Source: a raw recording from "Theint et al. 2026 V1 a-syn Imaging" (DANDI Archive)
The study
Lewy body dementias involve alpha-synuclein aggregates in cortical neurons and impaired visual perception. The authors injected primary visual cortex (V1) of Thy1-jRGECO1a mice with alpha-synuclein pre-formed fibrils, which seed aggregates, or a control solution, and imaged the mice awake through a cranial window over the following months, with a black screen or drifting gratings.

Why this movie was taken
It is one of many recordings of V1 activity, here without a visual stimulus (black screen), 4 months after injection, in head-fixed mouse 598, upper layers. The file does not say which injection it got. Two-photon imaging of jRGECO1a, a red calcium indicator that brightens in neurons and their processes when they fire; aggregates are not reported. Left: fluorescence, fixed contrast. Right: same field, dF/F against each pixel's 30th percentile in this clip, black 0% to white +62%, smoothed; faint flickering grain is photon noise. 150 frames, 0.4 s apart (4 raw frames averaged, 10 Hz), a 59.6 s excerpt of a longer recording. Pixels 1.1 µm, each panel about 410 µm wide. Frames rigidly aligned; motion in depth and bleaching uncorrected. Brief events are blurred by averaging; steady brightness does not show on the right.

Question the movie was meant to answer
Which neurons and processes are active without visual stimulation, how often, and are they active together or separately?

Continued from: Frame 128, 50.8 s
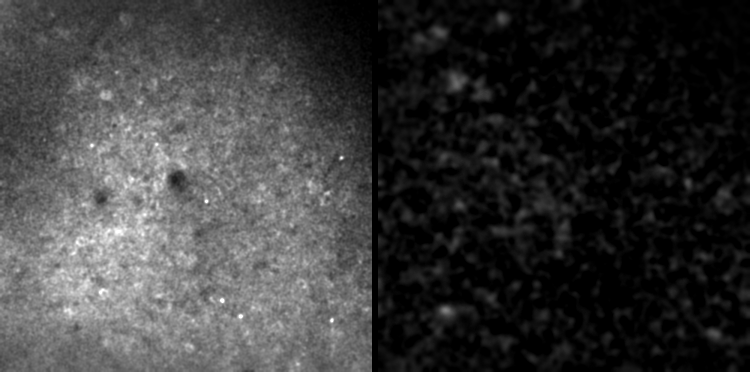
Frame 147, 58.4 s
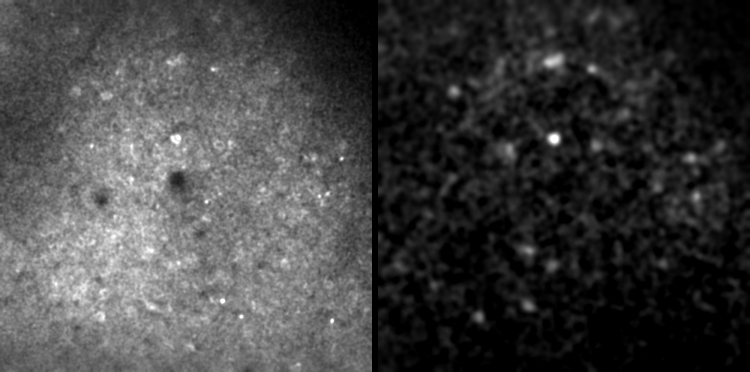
V1 goes from near quiet at 52.0 s to a succession of different leading neurons, ending in a wider rise at 58.4 s. The soma just above the large vessel is moderately raised at 54.4 s and fades to baseline over about 1.2 s. It is quiet at 56.0 and 57.2 s and then the brightest cell at 58.4 s, with a faint streak that may be its dendrite. Two separate bursts fit. Between them, the neuron that was brightest at 0.0 s leads at 56.0 s and a soma between the vessels leads at 57.2 s, which favours separate firing.

At 54.4 and 54.8 s an oblique row of spots lights up beside raised upper neuropil, either several cells or a stretch of dendrite. At 58.4 s an elongated upper signal, probably two touching somata close to the earlier upper pair, and several weaker somata join. Neuropil is 11 to 15% above baseline across the upper field but near zero at the bottom, while the puncta and resting tissue pattern hold. A shared drive that reaches the upper part of the field is therefore a better reading than a tilt of the plane.

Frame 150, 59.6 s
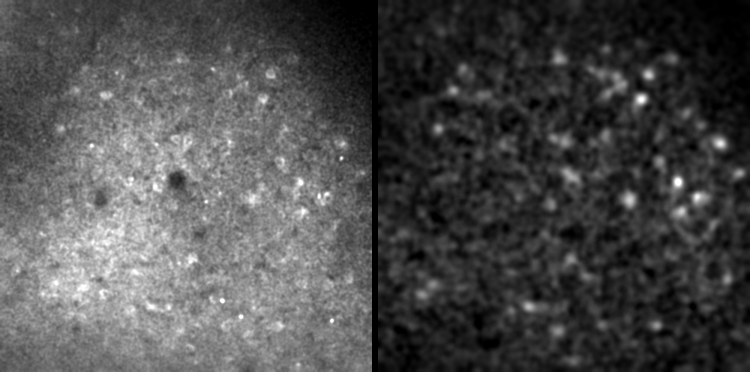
A group of upper-right neurons gives the movie's best case for cells active together. Two neighbours about 25 µm apart go from undetected to strongly raised at 58.8 s, hold through 59.2 s and fall to about half at 59.6 s. Three cells farther right follow the same course; one is nearly gone by 59.6 s and two are at about half. A sixth, lower on the right, also joins. Their common onset, plateau and decline, with an unchanged tissue pattern and only mildly raised local neuropil at 58.8 s, make shared input plausible. One of the neighbours also fired at 22.4 and 23.2 s. At 58.8 s the soma that led at 4.8 s bursts as well but is down to a third by 59.2 s, and an elongated signal near the bottom starts earlier, at 58.4 s, so these are probably separate.

The soma above the vessel falls by more than half within 0.4 s, as clearance after its burst at 58.4 s allows. At 59.6 s about fifteen somata and the whole neuropil (9 to 15%) are raised, the widest joint activation of somata in the clip.

Over the minute, small changing sets of neurons fire, often separately, on top of field-wide swings in neuropil activity. Absolute spike rates cannot be read, and nothing here identifies an effect of alpha-synuclein.

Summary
In awake V1, spikes let calcium into projection neurons, so jRGECO1a brightens within a frame and, in Thy1 mice, halves in about 0.1 to 0.2 s once firing stops [PMC6181368]. Without a stimulus, recurrent input and behavioural state probably drive the firing. Two kinds of activity overlapped. Single somata fired in brief bouts, mostly in changing small sets, and a few held longer: an upper-right neuron (3.2–7.2 s), one near the large vessel (28.4–29.2 s) and one of an upper pair (39.6–40.8 s). Over these, the neuropil rose and fell across the field: wide rises at 0.0, 4.8, 17.2, 29.6, 34.4, 46.0 and 59.6 s, and lulls at 0.4–0.8, 30.4–31.6 and 32.8 s. These swings are probably real synaptic and axonal activity. Calcium-insensitive puncta kept their average brightness between the highest and lowest neuropil levels, and the resting tissue pattern hardly changed. A true focus change was evident only at 34.8–35.6 and 38.4 s; smaller ones at 12.0, 22.0 and 26.0 s cannot be excluded. At 46.0 s the puncta brightened slightly too, so part of that rise may not be calcium. The clip ended with at least five upper-right neurons firing together (58.8–59.2 s), then about fifteen somata and the whole neuropil raised at 59.6 s.

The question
Largely answered for somata. About 110 soma-sized sites were clearly raised at least once in the minute, some 47 of them three or more times and the most active about eight times; lower-amplitude firing was missed. Typically two were raised at once (middle half of frames 1 to 5), at most fifteen. Most fired separately: the average correlation between pairs was near zero once the local neuropil was removed. They were not fully independent. The number raised varied about twice as much as expected from unrelated timing, even without the final burst and the focus-shift frames, and rose with the neuropil (correlation about 0.5). Recurrent cells include the soma below centre, one above the large vessel, an upper pair and a lower-left-edge cell. Individual processes are barely resolved, but pooled axons and dendrites are active together across 400 µm, in line with coherent neuropil in mouse V1 [PMC5519560]. Spikes cannot be counted from averaged calcium signals, and no effect of alpha-synuclein can be inferred.

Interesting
1. At least five upper-right neurons rose, held and dimmed together (58.8–59.6 s) with little change in nearby neuropil at first. They may be a small ensemble with shared input. Confidence is moderate that they fired together, low that they form an ensemble, from one event. Test: look for repeated coactivation in the full recording against shuffled event times.

2. The soma below centre fired in many separate bouts (14.8–27.6, 36.4, 41.6–46.0 s), whereas most cells appeared rarely; it lies about 33 µm from the neuron brightest at 0.0 s. It may belong to an especially active minority. Confidence is moderate. Test: follow its event rate across sessions.

3. Neuropil swings recurred within seconds and recruited few somata, most strikingly at 46.0 s. Shared input that mostly stays below burst threshold, or axonal activity from outside the field, could explain this; changes in arousal or movement may set its timing. Confidence is moderate for a neural origin overall and low for the cause. Test: align the swings with pupil, running and LFP records, with a calcium-insensitive fluorophore as a depth and brightness reference.

